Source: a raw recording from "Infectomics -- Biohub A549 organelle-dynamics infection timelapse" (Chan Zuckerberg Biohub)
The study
Live A549 human lung adenocarcinoma cells carrying fluorescent reporters are imaged in 3D over time on Mantis, a combined label-free and light-sheet microscope. With this marker, 45 fields from five wells received dengue virus (MOI 5) and 9 fields from one well were uninfected controls.

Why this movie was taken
It is one dengue field from a collection made to follow organelles during infection; nobody chose it for what it shows. Left panel: fluorescence, green = SEC61B (endoplasmic reticulum), magenta = pAL40 (viral infection reporter). From general knowledge, not the record, flavivirus sensors of this kind are anchored in the endoplasmic reticulum and move into the nucleus once cut by the viral protease. Right panel: label-free phase of the same field, one plane. 67 frames, 30 min apart, 3 h to 36 h after infection (taking the archive's 'hours post perturbation' as the first frame); 0.227 µm per pixel. Fluorescence is a projection that may not span the cells' whole depth, shown with fixed contrast and gamma 0.7; the brightest parts can saturate. Bleaching, drift and focus are uncorrected. Virus was added before filming began.

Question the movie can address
Do the distribution and brightness of the two markers, and the cells' shape and number, change over this period, and if so when and in which cells?

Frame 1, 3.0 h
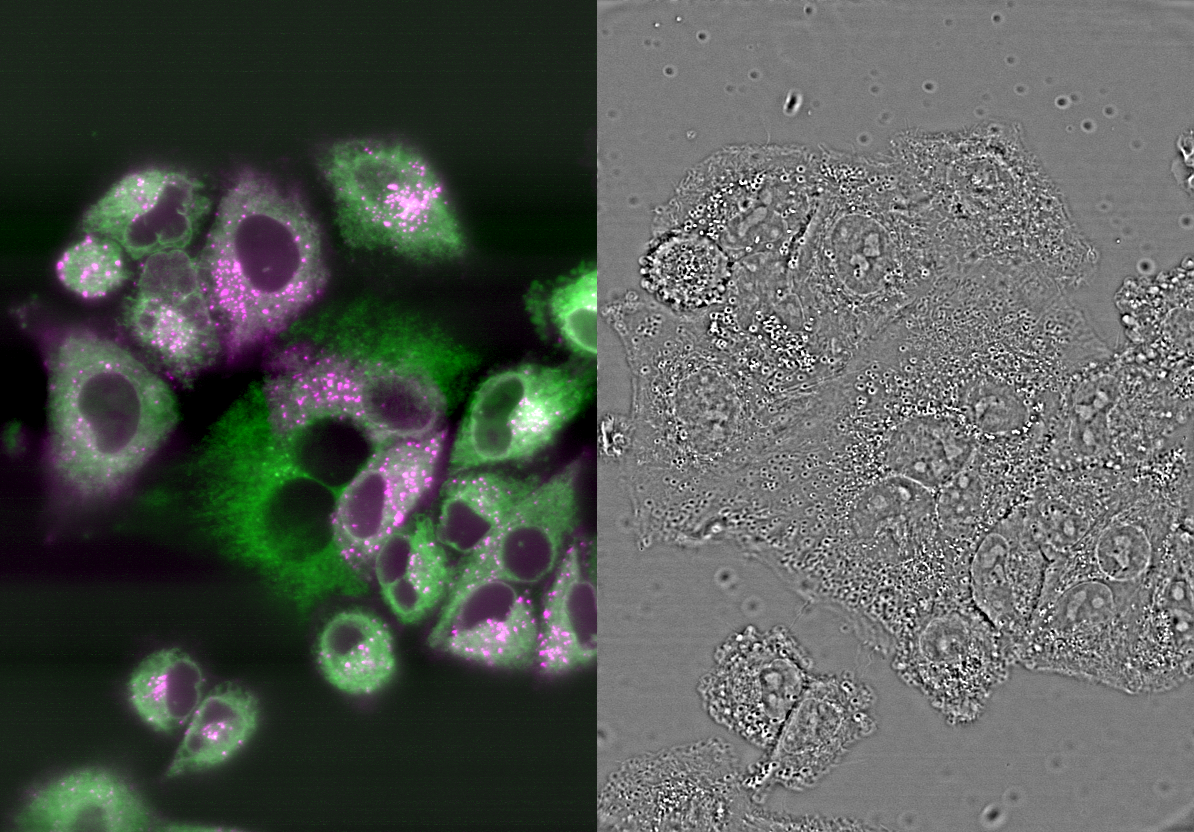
These A549 lung epithelial cells carry a marker on the organelle dengue virus depends on. SEC61B is a subunit of the channel that feeds new proteins into the endoplasmic reticulum (ER), and it outlines the ER through the cytoplasm and around each nucleus. In other work, dengue enters by endocytosis, its RNA is translated at the ER into one polyprotein, the viral protease NS2B-NS3 helps cut this apart, and replication then remodels ER membrane. If pAL40 is a sensor of the usual kind, that protease would release it into the nucleus, so the movie can test when, and in which cells, viral protein becomes active.

At 3 h the cells show little sign of that. Nuclei remain much dimmer than cytoplasm in pAL40, with only a faint haze that may be out-of-focus light or a little uncut reporter. Most reporter lies in the cytoplasm, partly in bright puncta clustered beside nuclei, probably lysosomes or aggregates. Expression varies: one large, apparently binucleate cell has strong SEC61B but almost no pAL40, so it could be infected without reporting it. Most cells are spread in a joined island with intact nuclear outlines and clear nucleoli; one rounded cell at its edge could be dividing, loosely attached or dying.

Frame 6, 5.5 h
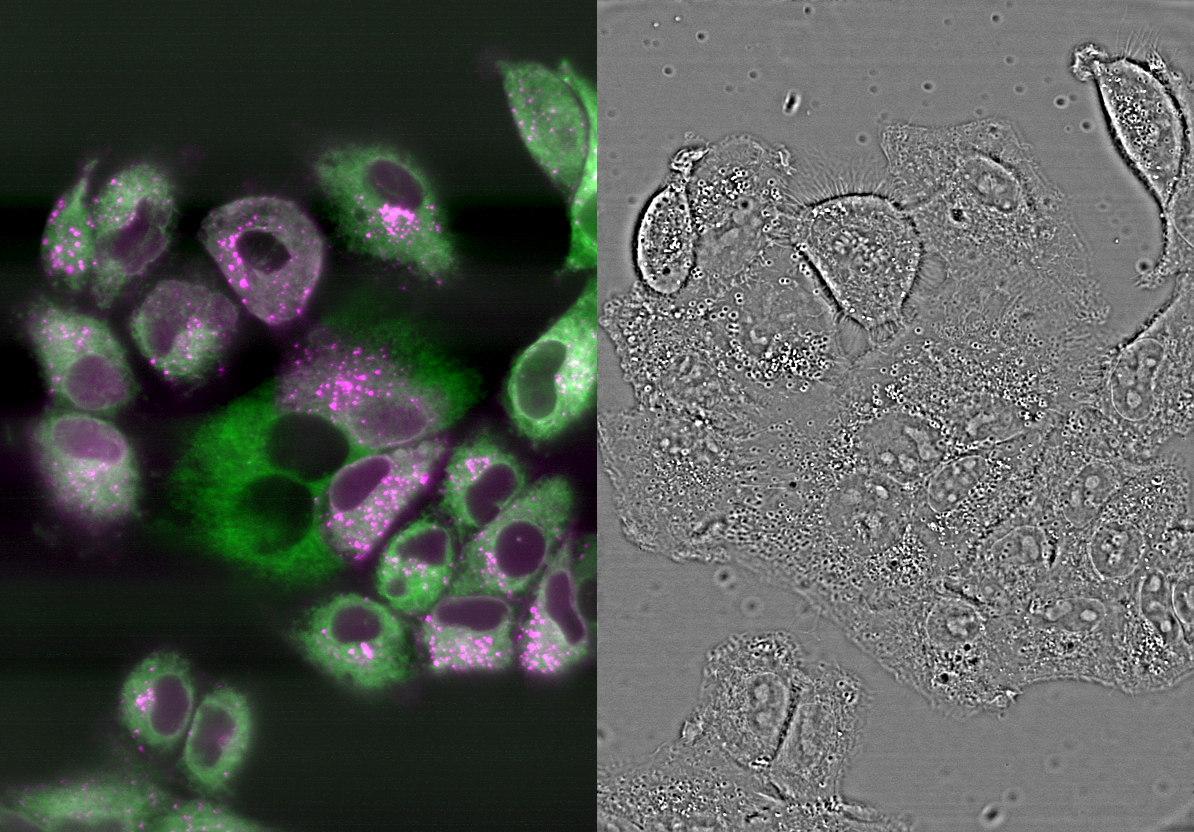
Infection has not yet stopped these cells from cycling. The large cell at the island's outer edge divides: it is flat at 3.5 h, rounded by 4.0 h with its ER excluded from an irregular central zone, probably the spindle and chromosomes, and by 4.5 h is two daughters that then spread. The large pAL40-rich cell nearby is now probably in mitosis too, its clear oval nucleus replaced by an irregular ER-free centre as it rounds up on retraction fibres. The small rounded edge cell has not divided; it elongates and shifts, so loose attachment or migration fits better.

The new daughters' nuclei carry more pAL40 haze than their parent's did. This could be early protease cleavage, but reporter trapped as the nuclear envelope reforms, or out-of-focus light from thicker cells, is at least as likely. Most non-dividing cells keep nuclei dimmer than cytoplasm, so there is no clear wave of reporter activation. Strongly SEC61B-positive cells also migrate in from beside the island.

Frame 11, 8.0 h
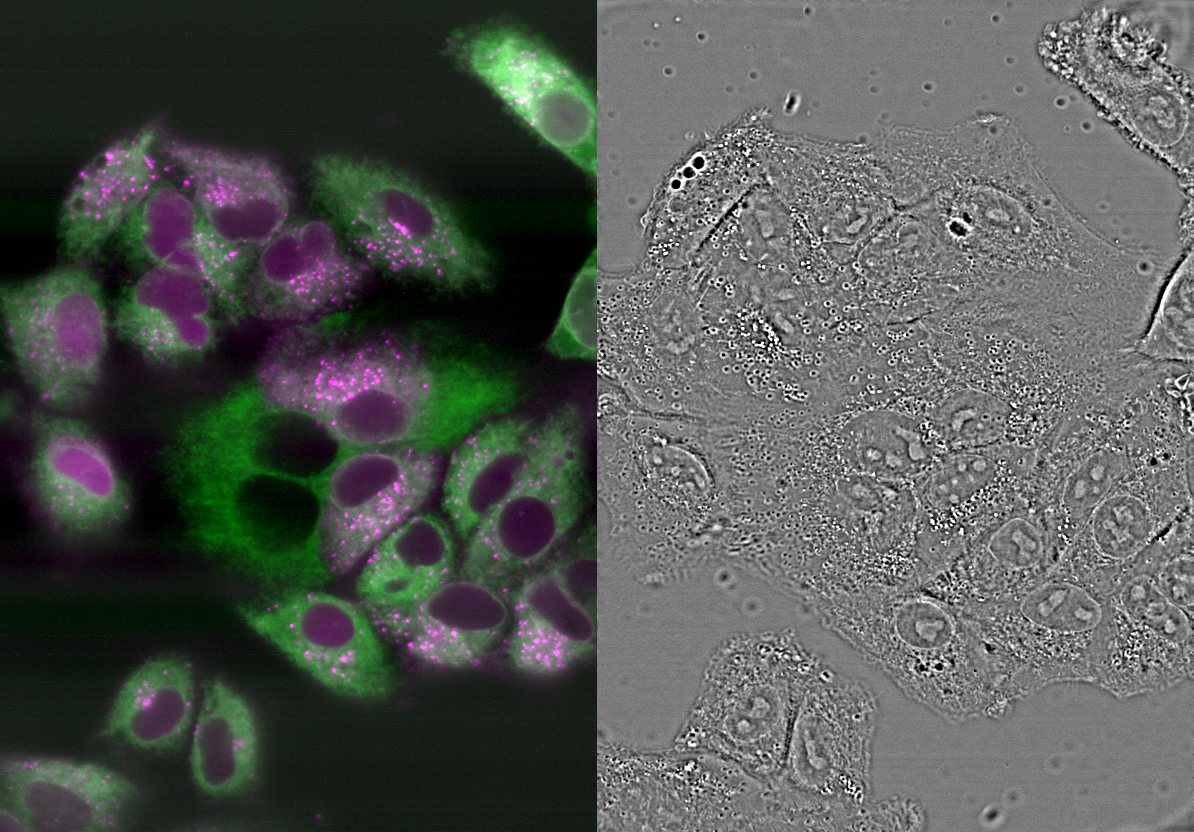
The pAL40-rich cell completes mitosis, confirming the earlier reading: by 6.0 h it has split into two rounded daughters, its puncta shared between them, and by 6.5 h ER again outlines a nucleus in each. Both then flatten, and one nucleus becomes lobed. The small edge cell also spreads by 8.0 h, so it was loosely attached rather than dying.

The more interesting change is that pAL40 now rises in nuclei. The lower apparent daughter of the first division is clearly brighter than its surroundings from about 7.0 h, hours after its envelope reformed, which weakens simple trapping. A cell at the island's lower edge that has not divided since filming began does the same: its nucleus matches its cytoplasm at 7.0 h and is nearly twice as bright by 8.0 h. Recent mitosis is therefore not required, and protease cleavage with nuclear import fits both. The upper daughter and the lobed nuclei of the upper cluster rise more weakly. Compaction of the lower daughter's nucleus could still concentrate signal, and import of degraded reporter remains possible. The binucleate cell still lacks reporter, and no field-wide activation or ER collapse is visible.

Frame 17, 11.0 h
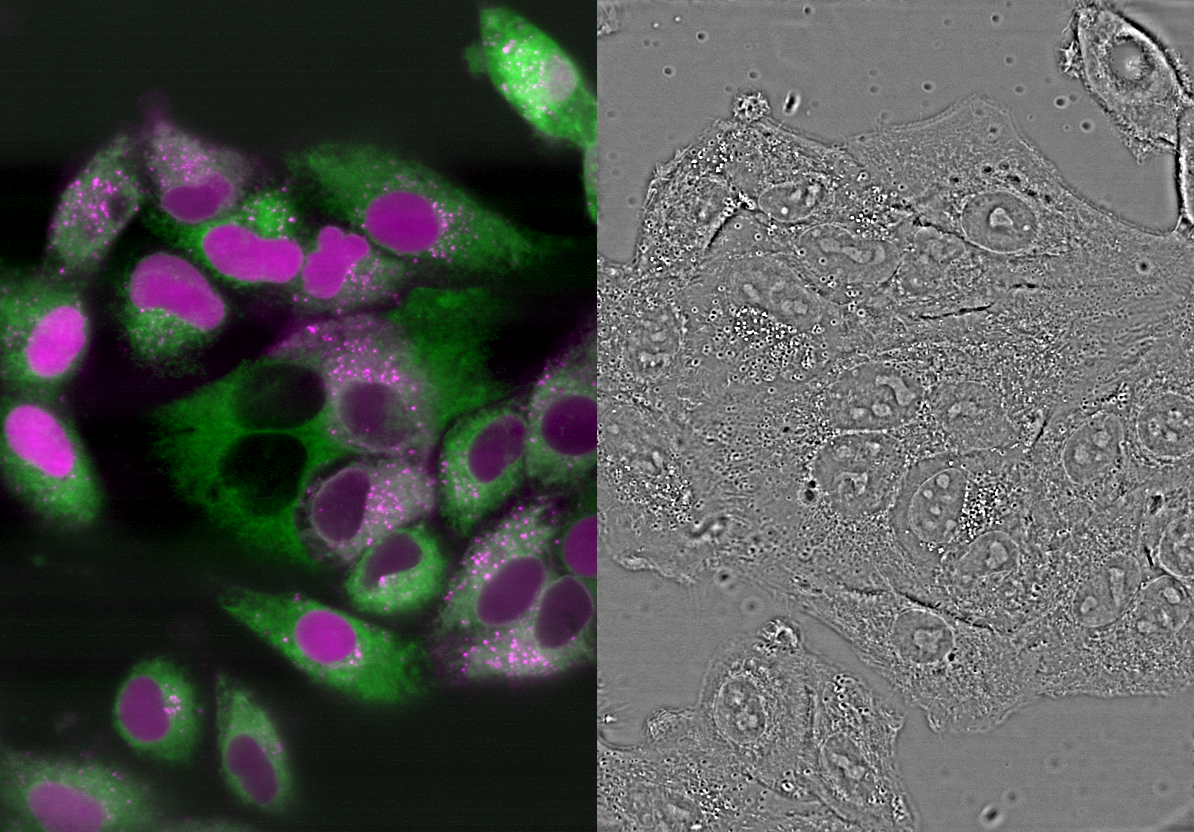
Reporter activation now spreads through part of the island, cell by cell, as expected if viral protease is accumulating. The lower daughter of the first division still leads and its sister follows within about an hour, perhaps because both inherited infection from their parent. The undivided cell at the island's lower edge keeps pace, its nucleus more than doubling in pAL40 between 8.0 and 11.0 h. From about 8.5 to 10 h, pAL40 also climbs in the nuclei of the upper cluster, including lobed ones, and in a spread cell beside it that was not seen to divide.

In these cells the diffuse cytoplasmic pAL40 falls while SEC61B remains, so reporter is probably being released from the ER and imported. Fading puncta are a poorer guide, because they also fade in uninfected cells. The leading nucleus keeps roughly the same area, about 140 to 150 µm², while its signal rises by about half, so compaction is not concentrating the reporter.

The reporter-rich cells beside the binucleate cell keep nuclei dimmer than cytoplasm, arguing against a field-wide imaging change; they may be uninfected or at an earlier stage. Activated cells stay spread with visible nucleoli and no ER collapse, so protease activity, if that is the cause, precedes overt damage.

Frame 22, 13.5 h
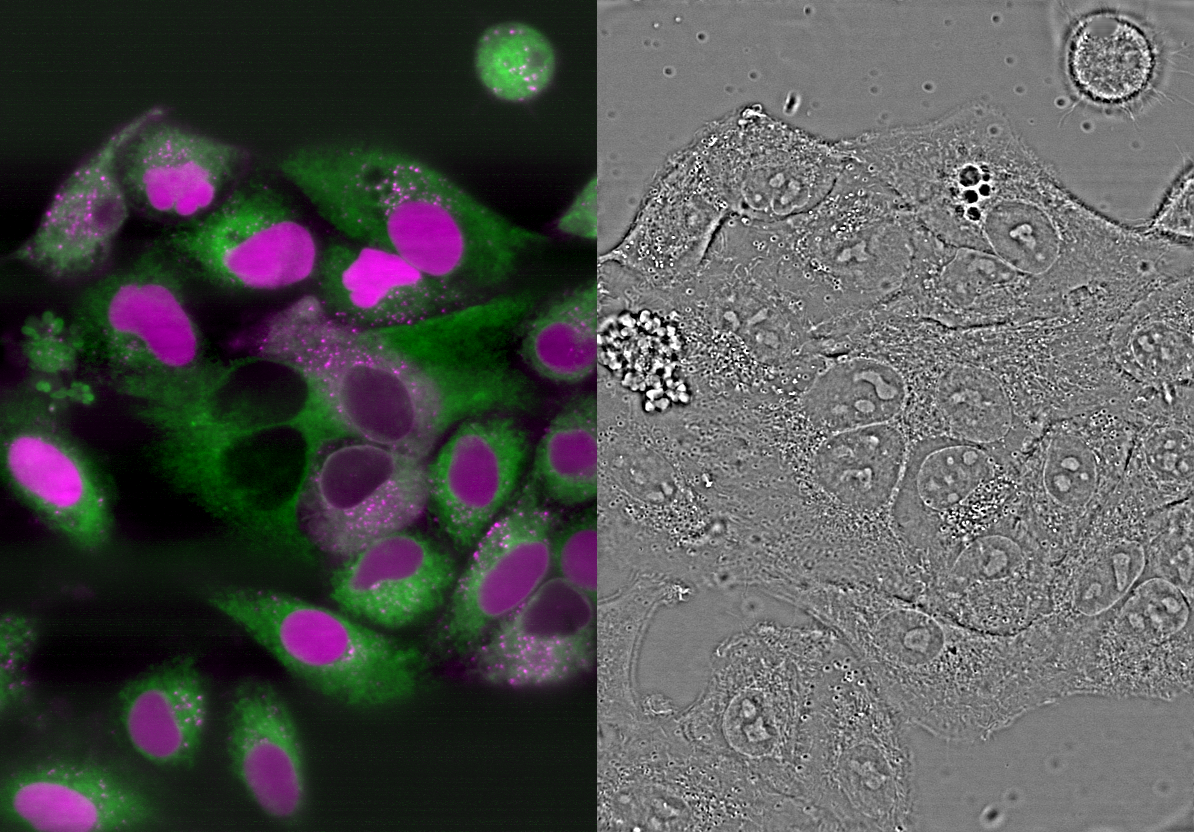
The first reporter-activated cell now dies, abruptly. The upper daughter of the first division kept a bright pAL40 nucleus that narrowed at its waist by 12.5 h, yet the cell still looked attached at 13.0 h. By 13.5 h it is a cluster of SEC61B-containing blebs with no visible nucleus, which fits apoptosis. Most of its pAL40 is gone from view; only faint signal remains in the blebs and in small puncta, so reporter has either escaped or lies in rounded material above the imaged depth. Dengue could be the trigger, but its sister, which activated earlier, remains intact, so reporter activation alone does not set the time of death.

Activation also keeps spreading: a cell at the island's upper margin fills its lobed nucleus with pAL40, while its immediate neighbour and the cells beside the binucleate cell keep dim nuclei. Division continues too, with an edge cell rounded at 12.0 h and apparently two daughters by 12.5 h. The isolated SEC61B-rich cell, whose nucleus already exceeds its cytoplasm in pAL40, rounds on retraction fibres, probably entering mitosis. One activated cell gains large ER-free vacuoles, of unclear origin.

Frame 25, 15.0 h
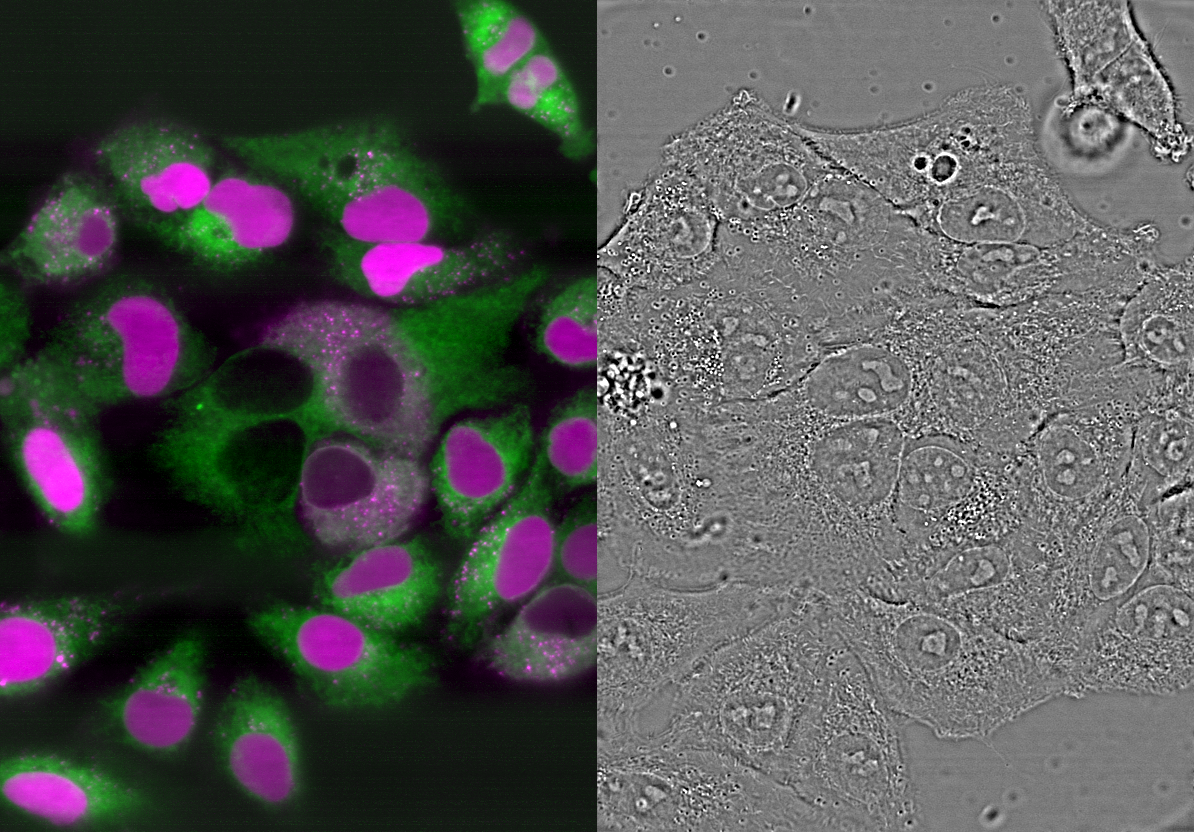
The isolated SEC61B-rich cell finishes dividing, confirming that its rounding was mitotic. It splits into two unequal bodies by 14.0 h, and these respread with nuclei by 14.5 h. pAL40 then fills both nuclei within about an hour, much faster than in the first division's daughters. The mother's nucleus already held pAL40 before she rounded, so released reporter probably dispersed in mitosis and was re-imported as envelopes reformed, although trapping is possible. At 15.0 h the smaller daughter's nucleus is in two lobes, from uneven reassembly or faulty chromosome segregation; this does not show that dengue caused it.

Activation also seems to reach the small cell at the island's upper left margin, whose nucleus now exceeds its cytoplasm in pAL40. The two reporter-rich cells beside the binucleate cell still resist. In one activated cell of the upper cluster, SEC61B has gathered into a dense mass beside the nucleus, which bends around it; this could be early ER remodelling or the normal crowding of ER near the cell centre. Activated cells otherwise stay attached, and cells below largely close a gap in the sheet, so motility persists.

The dying cell's blebs show more pAL40 at 14.0 h before fading, so some reporter stayed inside them.

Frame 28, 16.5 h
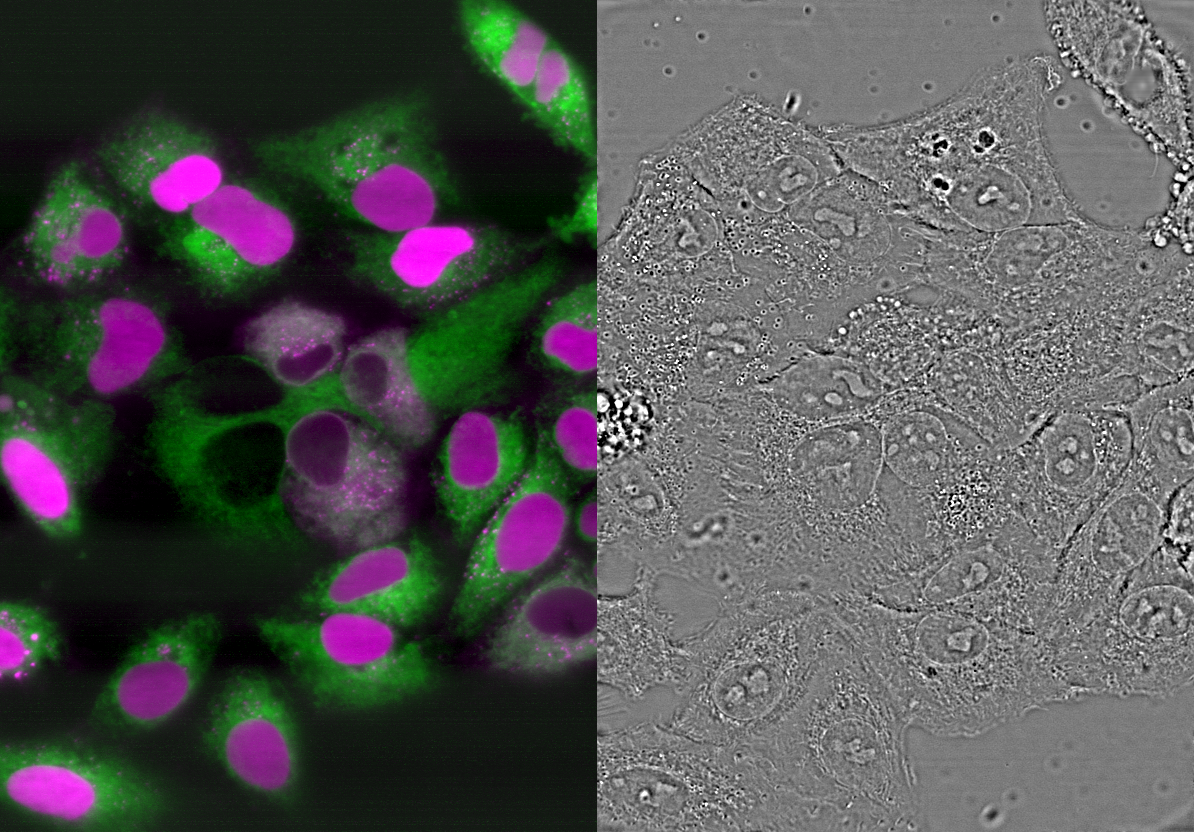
Two divisions over this interval help show how mitosis affects the reporter. An activated cell at the lower left edge of the island rounds up on retraction fibres by 15.5 h, and its pAL40, previously concentrated in the nucleus, spreads through the cell. By 16.0 h pAL40 collects in a nucleus again, and by 16.5 h it is bright. This supports the earlier idea that already released reporter disperses at envelope breakdown and is re-imported, although only part of this cell is in view.

The upper reporter-rich cell beside the binucleate cell, which had resisted activation, is flat at 15.5 h, rounded at 16.0 h and two daughters by 16.5 h. Both new nuclei remain dimmer than cytoplasm, so envelope breakdown alone has not filled them, probably because most reporter is still ER-tethered. Later import remains possible.

In the isolated pair, the smaller daughter's two nuclear lobes have merged into one rounded nucleus by 15.5 h, so uneven reassembly explains them better than faulty chromosome segregation. The pair's margins become covered in small blebs while attached, from stress or incomplete respreading. The large vacuole breaks into smaller bodies. Other activated cells keep intact ER.

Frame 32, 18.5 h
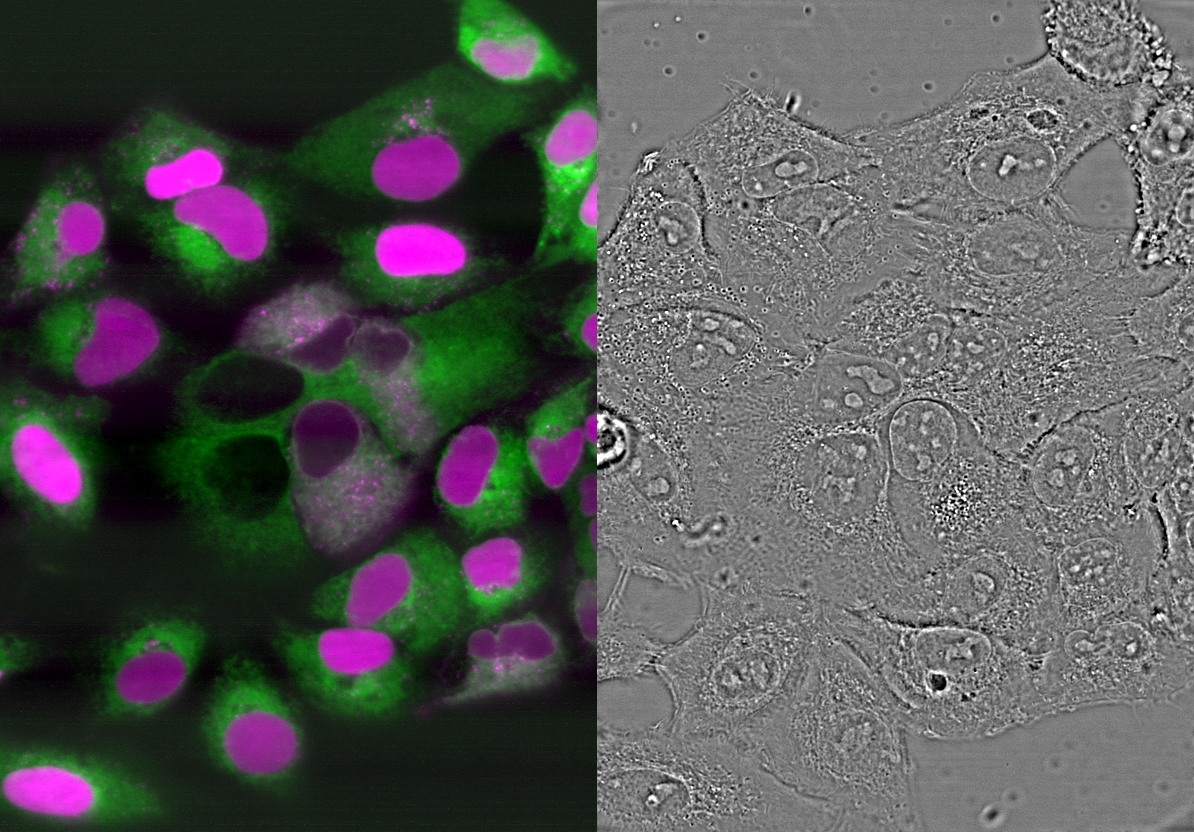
Two neighbouring cells at the island's lower right edge divide together, giving a side-by-side test of how mitosis affects the reporter. The activated cell loses its bright pAL40 nucleus by 17.0 h, and reporter spreads through its elongated body. Two rounded daughters are present at 17.5 h, and pAL40 fills both nuclei by 18.0 h. The reporter-rich neighbour also divides, but the daughter in view forms a dim, lobed nucleus. This supports rapid re-import of reporter already released before mitosis; trapping should have brightened both.

The resistant daughters beside the binucleate cell also keep dim nuclei two hours after division, so their reporter probably remains tethered and any protease activity low.

In the isolated group, the two sisters move apart by 18.5 h, each with a single pAL40-filled nucleus, so their division has separated them fully. Vacuoles shrink in one activated cell while others appear in a lower one, without obvious ER collapse.

